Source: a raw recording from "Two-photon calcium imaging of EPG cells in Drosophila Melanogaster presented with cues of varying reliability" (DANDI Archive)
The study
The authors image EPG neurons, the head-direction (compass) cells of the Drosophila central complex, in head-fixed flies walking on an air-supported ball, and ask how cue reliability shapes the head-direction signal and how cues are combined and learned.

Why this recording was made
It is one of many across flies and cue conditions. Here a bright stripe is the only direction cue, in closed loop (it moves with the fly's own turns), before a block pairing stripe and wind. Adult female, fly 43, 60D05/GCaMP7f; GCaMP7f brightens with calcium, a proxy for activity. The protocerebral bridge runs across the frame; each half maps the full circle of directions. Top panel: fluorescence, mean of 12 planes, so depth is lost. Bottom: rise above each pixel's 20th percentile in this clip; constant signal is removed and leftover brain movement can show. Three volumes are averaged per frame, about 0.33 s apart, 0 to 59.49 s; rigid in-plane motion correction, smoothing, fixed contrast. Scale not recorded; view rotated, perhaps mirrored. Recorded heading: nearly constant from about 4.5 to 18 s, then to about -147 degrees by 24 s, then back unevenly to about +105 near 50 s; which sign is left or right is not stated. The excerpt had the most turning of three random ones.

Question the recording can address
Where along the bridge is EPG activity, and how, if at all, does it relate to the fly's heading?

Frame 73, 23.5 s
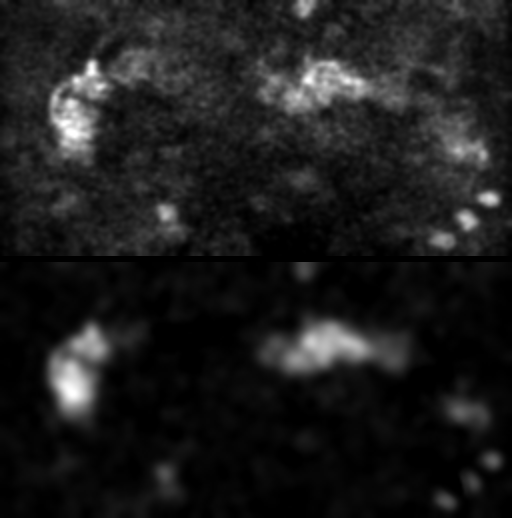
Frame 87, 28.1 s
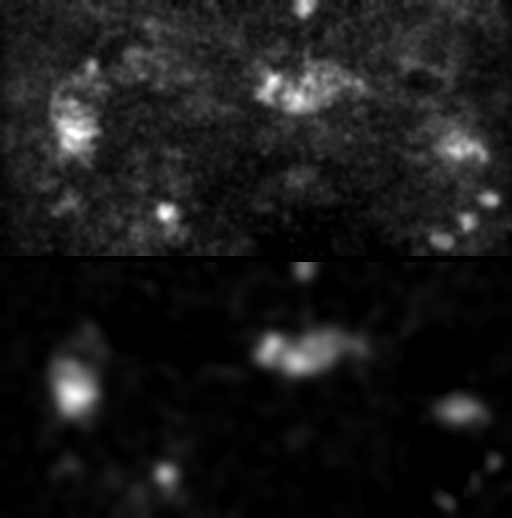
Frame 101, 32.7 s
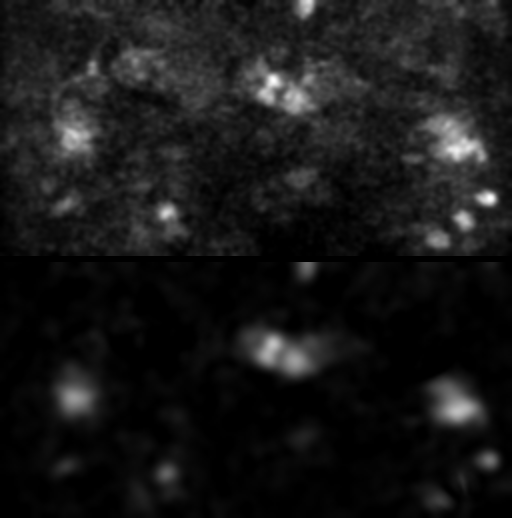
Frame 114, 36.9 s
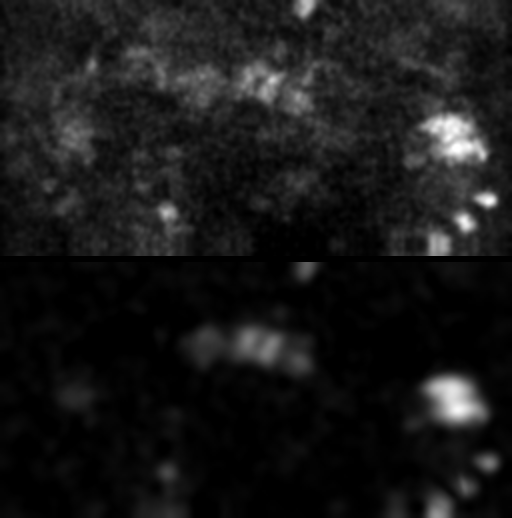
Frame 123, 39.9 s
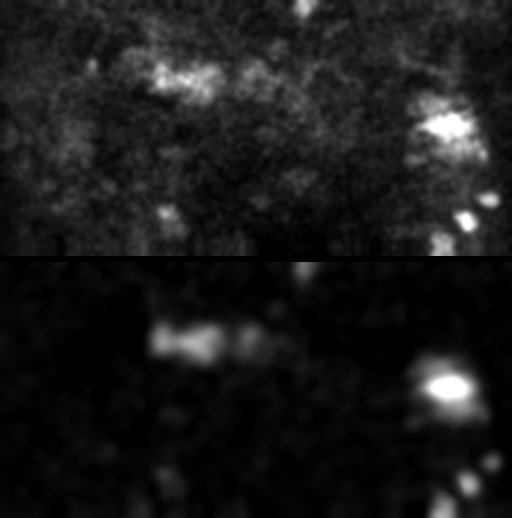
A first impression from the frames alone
The EPG bump nearly completes the circle while recorded heading stays about 106 degrees short. At 23.5 s the first-weaker half is active at its outer end and the next glomerulus inward, and the other half from beside the midline outward. At 54.9-59.5 s, having travelled the other way through each half, the bump again includes that same outer end and neighbour, plus an inner-to-middle chain in the other half. The two profiles look only about one to one and a half glomeruli apart around the ring. Recorded heading went from -147 to about +107, leaving a gap of 106 degrees. This fits the summary's gain of about 1.2 better than Note 20's 'gain near one'. Possible causes (inference): a path-integration gain above one, slow offset drift, unequal glomerular spacing, or a stripe display or ball-to-stripe mapping that does not span the circle evenly. Broad late profiles make the size of the mismatch approximate.

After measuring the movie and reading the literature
Fly compass mismatch is mostly a late slip
The fly's compass signal did move further than the recorded turning, but not because it runs 20% fast throughout: it followed turns about one-to-one for 30 seconds, then slipped by roughly 30-45 degrees near the end, with an uneven compass map probably adding the rest.

Three needed tests are missing: stripe position and heading at full sampling, full turns in the stripe condition, and plane-by-plane data for depth motion. What follows concerns one excursion in one fly.

Fly compass neurons carry one bump of activity in each half of the bridge, each half mapping the full circle. The first reader saw the bump nearly close the circle while recorded heading stayed 106 degrees short, and favoured a gain of about 1.2.

The observation is real. In three metrics the bump travelled 299-312 degrees and stopped 50-60 degrees short, a little over one glomerulus. Profile matching gives 71-74 degrees in one half and 40-42 in the other. In-plane motion is too small to matter.

A uniform gain of 1.2 does not hold. From 18 to 48 s the fly covered 235 degrees in both directions and the bump followed with slope 0.99-1.01. In the same fly's wind movie a 345-degree turn moved the bump 334 degrees. The excess appears after 48 s. At equal heading, 4 of 4 late pairs differ by 39-58 degrees, against at most 22 in 13 earlier pairs; the four share frames, and the separation is lost if a 0.6 s lag is assumed. Neither a constant gain nor a fixed map predicts this.

Several measurements oppose a pure step on a gain of one. Slope is 1.22 among the 8 earlier samples at high headings and 1.61 for late increments. A map that steepens above about +35 degrees, plus a step of 30-41 degrees at 54 s, fits best in 9 of 9 window and lag choices; with the first 4.5 s included, that steeper map alone beats gain one plus step. Fly 30 has slope 1.26 in an uncalibrated metric, and the coarse wind ruler is uneven. So I conclude that a late offset change is present and supplies much of the excess, and that an uneven map probably supplies the rest.

The cause is untested. Weak anchoring, self-motion error and ball-tracking slip all remain. Averaging 12 planes could hide depth motion. Choosing the excerpt with most turning, and comparing its two extremes, makes a passing offset change look like a gain error; heading every 1.5 s limits timing.

None of this is new in kind. The source paper's accuracy measure is the variance of this offset. Turner-Evans et al. describe drift and larger low-frequency shifts. A similar late shift occurs in 1 of 2 usable other movies; three others were not testable.

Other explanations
1. Uniform path-integration gain of about 1.2. For: end-to-end ratio; fly 30 slope 1.26. Against: slope 0.99-1.01 over 235 deg; same-fly near-full turn 0.97; worst AIC in 9 of 9 comparisons. About 4%.
2. Fixed uneven map or unequal glomerular spacing alone. For: steeper slope above about +35 deg, late increment slope 1.61, 18-48 s slope 1.22 at high headings, and AIC preference over gain one plus step when the first 4.5 s are included. The coarse wind ruler also gives unequal steps: 23.5-46.5 s spans about 262 deg of wind heading for 193 deg recorded, against gain one. Against: a fixed map must repeat at equal heading, and 4 of 4 late pairs do not; adding a step always helps. About 15% alone; likely a contributor.
3. Arena not spanning the circle evenly. Methods give a 360-deg panorama. About 2%.
4. FicTrac slip. Not testable with heading every 1.5 s; about 15% as a cause of the offset change.
5. Imaging artefact. In-plane shift excluded; depth motion untested because 12 planes are averaged. About 3%.
6. Calcium lag or heading timing. Pairs hold for 0-0.4 s; separation weakens at 0.6 s. About 4%.

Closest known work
Nearest: PMC5440168, Turner-Evans et al. 2017 (opened): EPG bump tracks heading in darkness 'albeit with some drift', with 'larger, low frequency shifts' as in Seelig and Jayaraman 2015, and occasional drifts in P-EN preferred heading. Same kind of event; this one occurs with a bright stripe. PMC12321575 (opened): same data set, offset variance per block, not within-minute shifts. PMC12724720 (opened): offset relatively constant in closed loop and variable in darkness. PMC5328262 (opened): model mapping a 270-deg arena onto 360 deg, relevant to the uneven-map rival. PMC10060160 (search result only): drift in head-direction neurons. What is left as new is only this instance, n = 1.

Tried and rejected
Peak-based glomerulus counting: outer left glomeruli are poorly separated, so I used population vectors. Whole-clip regression: residuals structured in time. My first report attributed the whole excess to an offset step and had not tested a hinge map; checks show a hinge adds to the fit, so that claim is narrowed. The hinge+step AIC values in a check are a coding error (and NaN or -inf values) and are replaced by a check. Wind turn as absolute ruler: coarse and lag-sensitive. Phase in flies 30 (stripe only), 38 and 45: unreliable.

